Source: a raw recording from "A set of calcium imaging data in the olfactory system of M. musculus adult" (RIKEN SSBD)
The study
Two-photon GCaMP imaging of sensory neurons, their axon terminals in glomeruli, and mitral/tufted cells in living adult mice, comparing activity during nasal airflow and during odors at several dilutions.

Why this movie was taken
It is one of a collection of odor recordings, not chosen for what it shows. The mouse is tracheotomized, with artificial sniffing, one cycle per 0.6 s (inferred). GCaMP3, brighter when calcium rises, is in mitral/tufted cells (dendrites in glomeruli, inferred). Odor: acetophenone 1:100 (from the file name). Stimulus times are not recorded; onset near 55 s is inferred from signal timing in sampled trials of the series. Both panels show the same 509 x 509 µm field (1.99 µm per pixel). Left: fluorescence in gray, lightly smoothed. Right: dF/F against the mean of 48-53 s, blurred 4 µm; black no change, red +30%, yellow +80%, white +150% or more, blue -25%, cyan -50%. 88 frames, 0.429 s apart, 3-frame running mean, 39.9 to 77.3 s of an 81 s recording. No motion or bleaching correction; sniffs are not resolved and fast flicker or banding may be aliasing.

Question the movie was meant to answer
Does fluorescence change around the inferred odor time, and if so where, in which direction and for how long?

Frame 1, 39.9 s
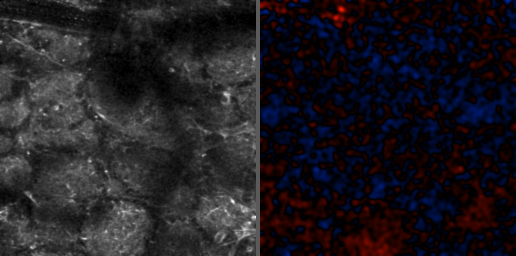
Mitral and tufted cells, the output neurons of the olfactory bulb, fill this field with their dendritic tufts. Each tuft branches inside a glomerulus, where axons of sensory neurons that, in mouse, typically express one receptor type release glutamate onto it. The rounded, finely textured territories are probably single glomeruli packed with GCaMP3-filled dendrites; brighter threads between them are likely dendrites running to their tufts. The dark bands include at least one blood vessel, which blocks light or lacks indicator.

Normally airflow and odor drive sensory axons, tufts depolarize and calcium enters, while periglomerular and short-axon cells hold activity back, so an odor can excite some glomeruli and suppress others. Acetophenone at 1:100, a fairly strong dose, will test which glomeruli respond, in which direction and for how long.

About 15 s before the inferred onset, the network sits near its baseline. Most glomeruli show only fine, mixed fluctuations that look like noise. The bright, dense glomerulus farthest from the large vessel, and more faintly its neighbours, sit modestly above their 48–53 s level. That could be ongoing sniff-driven activity, or slow bleaching or focus drift; one frame cannot separate these. The small patch beside the vessel may reflect movement.

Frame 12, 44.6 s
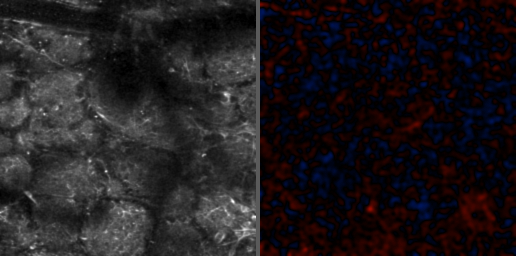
The mitral and tufted cells remain in their pre-odor state, with no glomerulus making a lasting shift. The bright, dense glomerulus farthest from the large vessel peaks about 8% above its reference near 41 s, sinks to about 3%, partly recovers to 5–7% at 43.8–44.2 s and is back near 3% by 44.6 s, when its bright, thread-rich neighbour is about 5% up. A bright cluster of processes near the field edge dips instead, to about −9% near 43.8 s. Bleaching alone should fall steadily and would produce neither the recovery nor the opposite dip, so it now looks unlikely as the only cause. Small changes in airflow-driven or spontaneous input to individual glomeruli could do this, as could slow aliasing of the unresolved sniffs.

A weak, broad rise around 42.5 s crosses glomerular borders and soon fades, so it need not be synaptic activity. The patch beside the vessel also disappears quickly, which fits movement. These swings, within about 10% for any glomerulus as a whole, set the background that any acetophenone response must exceed in size, duration and confinement to glomeruli.

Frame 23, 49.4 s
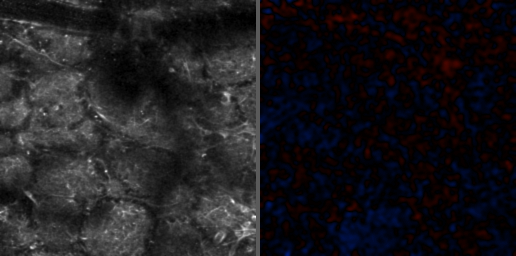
The mitral and tufted cells still show only small, short-lived calcium swings, about 5 s before the inferred odor onset. The bright, dense glomerulus wavers between about 1% and 5% above its reference until 47.2 s and sits slightly below it by 49.4 s. Its thread-rich neighbour is about 5% up near 45.5–45.9 s, then settles. Meanwhile a strip of dim territory between them stays about 4% low until about 48 s. The largest swing comes elsewhere: the dim territory beside the upper edge glomerulus falls to about −8% at 47.2 s and recovers within about two seconds.

Opposite changes in adjacent glomeruli argue against uniform bleaching or a shared change in brightness as the whole explanation. They would fit separate receptor inputs, perhaps with inhibition between glomeruli, but the swings are near the noise, and aliased sniffs could produce them too. The weak, broad rise in the centre of the field again crosses borders and fades.

The calmer map from about 48 s does not show that the network has quieted, because these frames belong to the 48–53 s reference.

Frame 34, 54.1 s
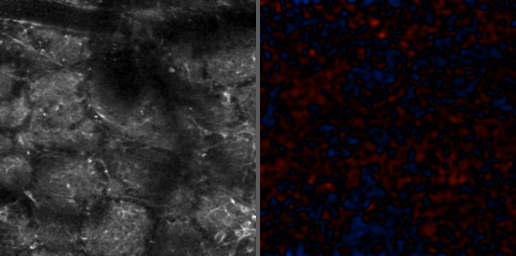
The mitral and tufted cells still show no acetophenone response about 1 s before the inferred onset: no glomerulus makes a lasting, bordered change. The bright, dense glomerulus goes from slightly low at 49.4 s to slightly raised at 50.2 s together with its neighbours, then drifts back to slightly low by 54.1 s, so its small swings continue in both directions.

At about 53.2 s a weak rise forms a band across several glomeruli and the tissue between them, and by 54.1 s it is more scattered. Input through one receptor type should stay within one glomerulus. A band fits better with a field-wide fluctuation, perhaps sniff-driven or from movement, caught at different phases as the scan proceeds line by line. This shared component cannot readily explain the earlier opposite swings of side-by-side glomeruli.

The flicker looks slightly stronger after 53 s, as expected once frames leave the reference window, so it is not evidence of arousal or early odor.

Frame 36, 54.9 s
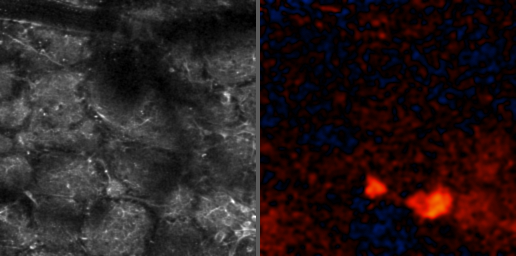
Acetophenone has probably begun to drive mitral and tufted cells: two small glomeruli switch on together, about when odor was expected. One is the small territory beside the bright, dense glomerulus, only about 30 µm across; the other, larger one lies next to its thread-rich neighbour. Neither stands out at 54.5 s, but by 54.9 s their tufts are up by about 35% on average and 40–50% at their brightest, with sharp edges and visibly brighter in raw fluorescence. Such an abrupt, bordered rise is several times larger than any earlier swing of a glomerulus and fits strong sensory-axon glutamate release, with calcium probably entering through glutamate receptors and voltage-gated channels. Averaging three frames blurs the onset and dilutes the rise.

The larger one was dim at rest, so low resting calcium or sparse labelling may enlarge its relative change; the smaller one was not, so this cannot explain the pair. The thread-rich glomerulus and the lower edge glomerulus rise weakly, by about 10%, which could be weaker or just-starting input or out-of-focus light. The bright, dense glomerulus is slightly low but already was before this rise, so inhibition is not shown.

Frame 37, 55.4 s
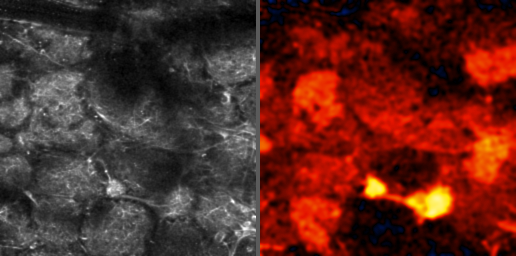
Acetophenone now recruits mitral and tufted cells in many glomeruli, turning a two-spot onset into a graded map. The first two territories climb to roughly 90–120%, while several separate glomeruli, including the large one below the vessel and two at the field edge near the thread-rich glomerulus, rise by about 30–60% within their borders. Weaker receptor input or a later sniff could explain their lag; averaging blurs it. The same pair is also ahead of the other glomeruli in two repeat trials of this field, so its lead probably belongs to its input rather than to chance.

A thin process joining the two strongest spots lights up too, so they may share neurons. Cell bodies around mouse glomeruli are typically only about 6–10 µm across (PMC6096045), so the smaller spot, about 30 µm wide, is a small tuft or side lobe rather than one tufted-cell body.

The bright, dense glomerulus and the dim territory next to it stay near baseline, which argues against a field-wide brightness change. They may lack input or be held back by inhibition. The diffuse rise elsewhere could be dendrites, weak input or out-of-focus light.

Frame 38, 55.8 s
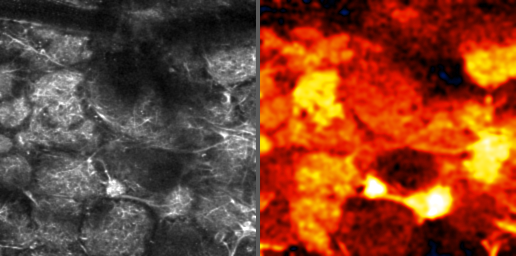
Acetophenone's drive deepens across the mitral and tufted cells. The two leading structures average about 130–145%, reaching the 150% display limit inside, while the large glomerulus below the vessel and the two at the field edge double their rise, to about 70–100%. The territories beside the bright, dense glomerulus reach about 50–60%. A second equal step like this is what a three-frame average makes of a single abrupt jump, so these glomeruli were probably recruited almost at once, roughly one frame (about 0.4 s) after the leading pair. That delay is close to one sniff cycle, which could mean that the leaders, perhaps with more sensitive receptors, responded to odor drawn in one sniff earlier.

The large glomerulus rises almost as a unit and stops sharply at its borders, as expected if its tufts share one receptor input. The adjoining tissue rises less, suggesting a separate glomerulus, and small gaps inside may be capillaries or unlabelled cells.

The bright, dense glomerulus is now raised by about 15%, so net suppression is not visible there, although out-of-focus light from the widespread rise could hide inhibition. The dim territory between it and its thread-rich neighbour stays near baseline.

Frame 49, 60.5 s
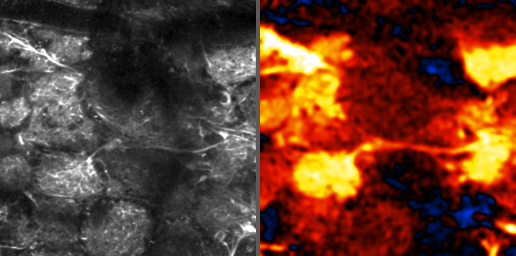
Acetophenone's response is splitting into brief and sustained components. The two leading structures peak at 55.8–56.2 s and then collapse, the larger first: it halves by about 56.7 s and is near 20% by 57.5 s, when the smaller still holds about 60%, fading to about 15% by 59.7 s. Unequal decay argues against one shared neuron setting both. Other glomeruli stay active, so odor removal alone is unlikely to explain it; receptor desensitization, block of overdriven sensory axons or GABAergic inhibition could.

The glomerulus joined by a stalk to the long dendrite-like process climbs to about 115% and eases to 95%, and the two edge glomeruli hold near 100%. The large one below the vessel slips to about 70%, and the territory beside the dense glomerulus falls from about 65% to 20%, so brief and sustained are ends of a range. Threads near the vessel reach the display limit. A tapered, cell-body-like structure about 15 µm long, beside the thread-rich glomerulus, climbs slowly to about 75%, unlike any tuft here.

The broad rise fades. From 58.8 s, fluorescence dips around the larger collapsed structure and in the thread-rich glomerulus, to nearly −20% in the deepest parts by 60.5 s, perhaps from suppression.

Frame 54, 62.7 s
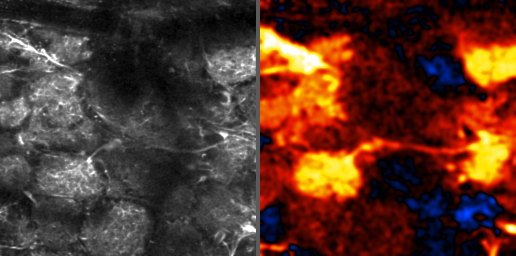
Mitral and tufted cells in the strongly driven glomeruli keep responding about 8 s after the inferred onset, while weaker responses relax. The glomerulus at one end of the long process and the two edge glomeruli slip to about 80–85%, and the threads near the vessel remain at the display limit. With GCaMP3, a plateau this long implies continued calcium entry, probably renewed by sniff-driven glutamate release. The glomeruli below those threads lose about the same fraction, some 15–20%, so the sustained inputs decline nearly in step here.

The process stays active, with two adjacent swellings at its bend and a short stalk into the glomerulus. This could be a tufted-cell body with its apical dendrite and a lateral dendrite carrying back-propagating spikes; mouse tufted cells with one tuft and a lateral dendrite running parallel to the glomerular layer are known (PMC6096045), but one plane cannot prove it.

The diffuse rise and the bright, dense glomerulus's weak signal sink toward baseline as the dips slowly widen, including one of about −9% in the territory beside the upper edge glomerulus. Inhibition or loss of ongoing sensory input could cause this, but loss of the overlying broad rise might simply unmask them.

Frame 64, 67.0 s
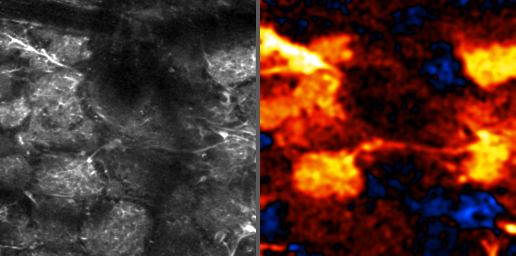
Mitral and tufted cells are adapting slowly and at glomerulus-specific rates, about 12 s after the inferred onset, with no abrupt fall to mark the end of odor. The glomerulus at one end of the long process holds near 80% until about 63.5 s, then sags to roughly 60–65%, while the two edge glomeruli and the large one below the vessel lose only about a tenth. Unequal decay under the same odor points to local causes, perhaps receptor desensitization, transmitter depletion or GABAergic inhibition on sensory terminals.

The sagging glomerulus fades by about a quarter across its tuft and slightly less where the stalk enters, and the stalk's swellings stay active. Tufts of different cells may be losing calcium at different rates, or the stalk's cell may keep firing. The threads near the vessel also begin to slip below the display limit at their margins.

The dip in the thread-rich glomerulus persists, averaging about −12% and near −25% in its deepest parts, and a smaller one settles beside the sagging glomerulus after about 64.8 s. Lasting, local dips fit lateral inhibition, but in other bulbs such dips in mitral and tufted calcium nearly always accompany a fall in glutamate input (PMC8059884). The dip beside the upper edge glomerulus merely waxes and wanes.

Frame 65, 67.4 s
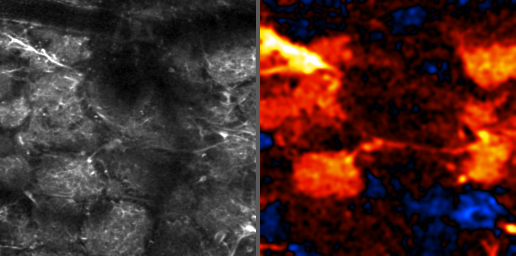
Acetophenone's drive to mitral and tufted cells now appears to fail in many glomeruli at once. In 0.43 s, the glomerulus joined to the stalk drops from about 60% to 40%, the two edge glomeruli from about 75% to 50–55%, and the weaker glomeruli below the threads to about 30–35%. After slow, unequal adaptation, a shared fast drop suggests that glutamate release is stopping everywhere, probably as odor leaves the nose, while calcium is cleared and GCaMP3 relaxes. A pause between sniffs or a brief brightness change could mimic it, so the fall must continue to confirm odor offset.

The stalk's entry point and swellings lose slightly less, and the core of the threads stays near the display limit, perhaps through slower calcium clearance or continued firing. The dips split: those around the thread-rich and stalk-linked glomeruli do not lift, while the territory beside the upper edge glomerulus rises from about −10% to baseline as its neighbour falls. Opposite changes side by side are hard to explain by dimming, and would fit release from inhibition there.

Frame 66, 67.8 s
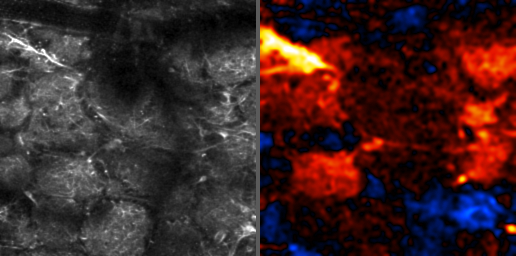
Acetophenone's excitation keeps falling in the mitral and tufted cells, so the shared drop was not a one-frame dip. The glomerulus joined to the stalk and the two edge glomeruli sink to roughly 25–35%, and the weaker ones below the threads to about 10–20%. This strengthens the case for odor offset about 12–13 s after onset, with glutamate release stopping and calcium clearing. A second step as large as the first is also what a three-frame average would make of one abrupt fall.

The long process fades almost to baseline while its swellings stay near 30–35%, up to about 50% at their brightest. A thick dendrite or cell body, with less membrane per volume, should clear calcium more slowly than a thin process, so continued firing is not required. The thread core also remains near 130%.

Tissue between the stalk-linked glomerulus and the weaker ones now slips below baseline. Inhibition outlasting excitation could cause this, or fading out-of-focus light could unmask an earlier dip; the same tissue dips at this moment in two repeat trials, which argues against a chance scan effect. The dip in the thread-rich glomerulus deepens to about −18%, while the territory beside the upper edge glomerulus rises to about +10%.

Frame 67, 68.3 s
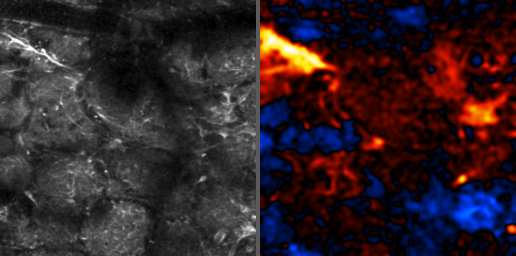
Odor drive to most mitral and tufted tufts now looks almost gone, while two neighbouring structures brighten. The two edge glomeruli drop from about 30% to below 10%, and the stalk-linked one keeps only thread-like dendrites, strengthening the case for odor offset. Three nearly equal steps are what a three-frame mean makes of one abrupt fall, so most of the loss probably took no more than one frame, about 0.4 s. GCaMP3 can relax that fast: in heart cells its fluorescence decays in roughly 0.25 s (PMC4630588), so no focus shift is needed. The same fall comes at the same time in two repeat trials, as expected of a timed odor.

Against this fall, the bright process cluster between the edge glomeruli climbs from about 30% at 67.0 s to nearly 50%, and the weak territory beside the upper one goes from about −10% to +20%. That territory was below baseline during odor, so a rise through baseline now fits a rebound from inhibition, though inhibition is not recorded.

Below-baseline tissue widens above the stalk-linked glomerulus, and the thread-rich glomerulus sinks to about −20%, consistent with outlasting inhibition or unmasking. The threads near the vessel remain high but have begun to fall.

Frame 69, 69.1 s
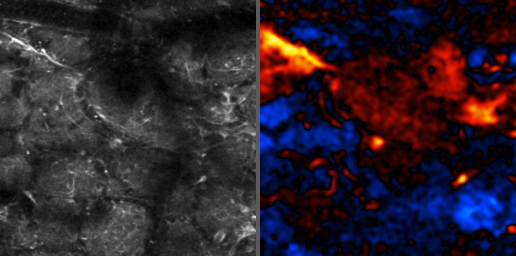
The mitral and tufted cells now look past the main loss of odor drive and into an aftermath that differs by glomerulus. The stalk-linked glomerulus and the weaker ones below the threads settle at or below baseline, their dips merge with the older ones, and the thread-rich glomerulus deepens to about −24%. Inhibition outlasting glutamate release could do this, as could a loss of ongoing input. Curved dendrites stay raised amid this darker neuropil, which fits slower calcium clearance in thicker compartments. The thread core near the vessel falls about a second later than the glomeruli, from above 100% to about 60%.

Of the two swellings on the stalk's process, the one at the stalk fades to about 5%, but its neighbour brightens from about 35% at 67.8 s to 53%. Slow clearance cannot raise calcium, so that compartment probably received new input or fired. The cell-body-like structure beside the thread-rich glomerulus also stays near 75%.

The territory beside the upper edge glomerulus holds near 22% and fills to its border, while the process cluster stays near 45%, so an off-response remains likely. The upper edge glomerulus shows raised threads flanked by dips, probably single dendrites outlasting their neighbours. A weak rise begins in the dim centre.

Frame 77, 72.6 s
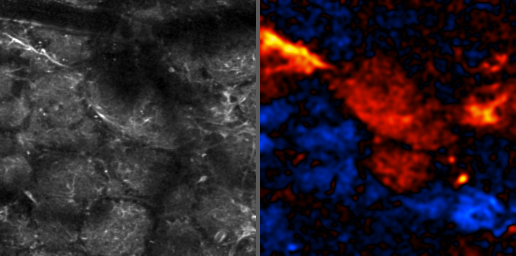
Two adjacent central glomeruli now gain calcium slowly, several seconds after the main excitation ended. The dim upper one builds from about 10% to 20%, with its brightest parts near 30%, and the one below it goes from near baseline to about 15%, with a darker seam between them. The rise that began diffusely now has borders, making tuft activity more plausible. Such a gradual climb probably reflects a late off-response, perhaps as inhibition lifts, or continuing sensory input; in mouse, about 2% of odor-responsive glomerular regions have been reported to answer odor offset (PMC3578271). Low resting fluorescence may inflate the percentages, but the fine texture of the upper glomerulus is unchanged and both rises recur in two repeat trials, so slow focus drift is unlikely.

Meanwhile the territory beside the upper edge glomerulus returns to baseline by about 72.1 s, so its rebound was brief. The stalk's brighter swelling also fades, from about 53% to 15%. Late responses therefore follow one another at different sites, which uniform brightening cannot do.

The bright process cluster stays near 45%, the threads near the vessel near 55% and the cell-body-like structure beside the thread-rich glomerulus near 75–85%, while the dips persist, so the network has not returned to its pre-odor state.

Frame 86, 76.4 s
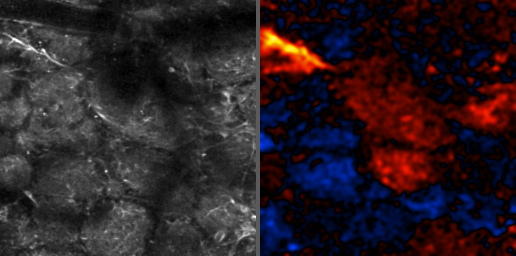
The aftermath of the odor now divides between recovery and a continuing late response. The two central glomeruli uncouple: tufts in the upper one lose calcium, falling from about 20% to 12%, while those in the lower one gain slightly, from about 14% to 17% and up to 27% at their brightest, with the darker seam preserved. This supports separate inputs and makes a shared brightness or blood-volume change less likely, although an off-response remains a guess.

The thread-rich glomerulus recovers from its deep dip, mostly after 74.3 s, to about −5%. Lifting inhibition or returning input could explain this. The compact, cell-body-like structure beside it, bright since the odor, falls from about 73% to near baseline by 75.2 s and dims in raw fluorescence. A shift of focal plane could in principle do both, but the nearby dense glomerulus keeps its fine texture, and the same cell fades late in two repeat trials. It therefore probably stayed active for about 6 s after the shared fall.

The process cluster also relaxes, to about 25%, whereas the threads near the vessel stay near 55% and other dips remain. Even about 9 s after the shared fall, the network has only partly recovered.

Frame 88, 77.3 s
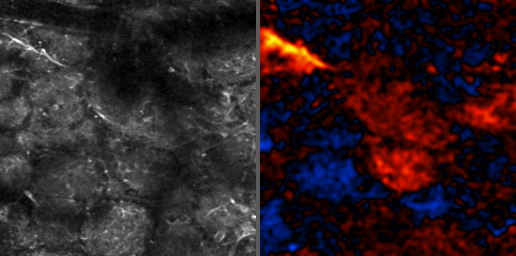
The mitral and tufted cells barely change in this last second, so the late, glomerulus-specific aftermath persists. The lower central glomerulus edges up to about 20% within its borders, near 30% at its brightest, and the upper one holds near 11%. Tufts still rising about 10 s after the shared fall probably reflect a prolonged off-response or ongoing input rather than leftover GCaMP3 decay. Slow focus drift is unlikely, because the upper glomerulus keeps its texture and the lower one ends similarly raised in two repeat trials.

The bright, dense glomerulus edges from just below to just above baseline, the thread-rich one reaches baseline, and shallow dips around them fade, as lifting inhibition would predict. Yet tissue near the large vessel slips slightly the other way, and most of these changes are within the earlier flicker, so a sniff-phase scan effect could explain them.

The dips in the stalk-linked glomerulus, about −10%, and just below the lower central one remain, and the threads near the vessel stay high. The movie therefore ends before full recovery, with possible suppression outlasting most of the excitation.

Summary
Sensory axons excite mitral and tufted cell tufts inside glomeruli, while local interneurons can restrain them; GCaMP3 reports the resulting calcium. From 39.9 to 54.5 s the tufts showed only small fluctuations, within about 10% per glomerulus. By 54.9 s two small, linked structures switched on, followed about one frame later by an abrupt, graded response in many glomeruli, probably as acetophenone drove their sensory inputs.

The leading pair peaked near 56 s; the larger was nearly gone by 57.5 s, the smaller by about 60 s. The stalk-linked and edge glomeruli stayed strongly active, then adapted at different rates. Between 67.4 and 68.3 s most lost their excitation together, in what was probably one abrupt fall at odor offset, although no stimulus record confirms it. From 58.8 s other regions dipped below baseline.

After the fall, responses came in turn: a territory beside the upper edge glomerulus, dipped during odor, rose to about 22% and faded by 72 s; the upper central glomerulus peaked near 20% at 72.6 s; the lower one was still rising, near 20%, at 77.3 s. Threads near the vessel stayed near 55%, so recovery was incomplete.

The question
Yes: fluorescence changes around the inferred odor time. The movie shows this clearly, but answers only partly on cause and duration. Increases begin at 54.9 s (compare 39.9 s), spread by 55.8 s, and remain strong at 62.7 s in the stalk-linked and edge glomeruli and the threads near the vessel. The leading pair lasts about 2–5 s; sustained glomeruli last about 12–13 s, until 68.3 s. Decreases occupy the thread-rich glomerulus from 58.8 s, deepen to about −24% at 69.1 s and recover by 77.3 s; the stalk-linked glomerulus dips later (to about −10%). Two repeat trials of this field show the same onset, fall, dips and late rises, and the tissue did not shift sideways, so chance drift is unlikely; odor-locked blood or tissue changes and the form of suppression are not separated. Without stimulus times or an odor-free trial, odor is not proved to cause each change.

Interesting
1. The earliest responders stop first. Their brief response beside sustained glomeruli could reflect desensitization, block of overdriven axons, or inhibition. The timing difference is clear and recurs in two repeat trials; the mechanism is a guess. Image sensory terminals and tufts together across dilutions, then block GABA receptors: if axonal calcium persists while tufts fall, the limit is probably downstream of axonal calcium entry.

2. A bright process with two swellings joins the stalk-linked and a lower edge glomerulus (62.7 s). It could be a tufted cell whose dendrite carries spikes past other glomeruli. Confidence is moderate for one neuron, low for its type; crossing processes are possible. Fill single cells and image a fast z-stack.

3. A territory that dips during odor rebounds at its end, and two central glomeruli rise later, in sequence (68.3–77.3 s). Released inhibition could do this, but suppressed mitral and tufted calcium usually mirrors reduced glutamate input (PMC8059884). Confidence is high that the rises are real, low about their cause. Image glutamate and calcium together, with recorded valve times, airflow-only trials and a calcium-insensitive second fluorophore.

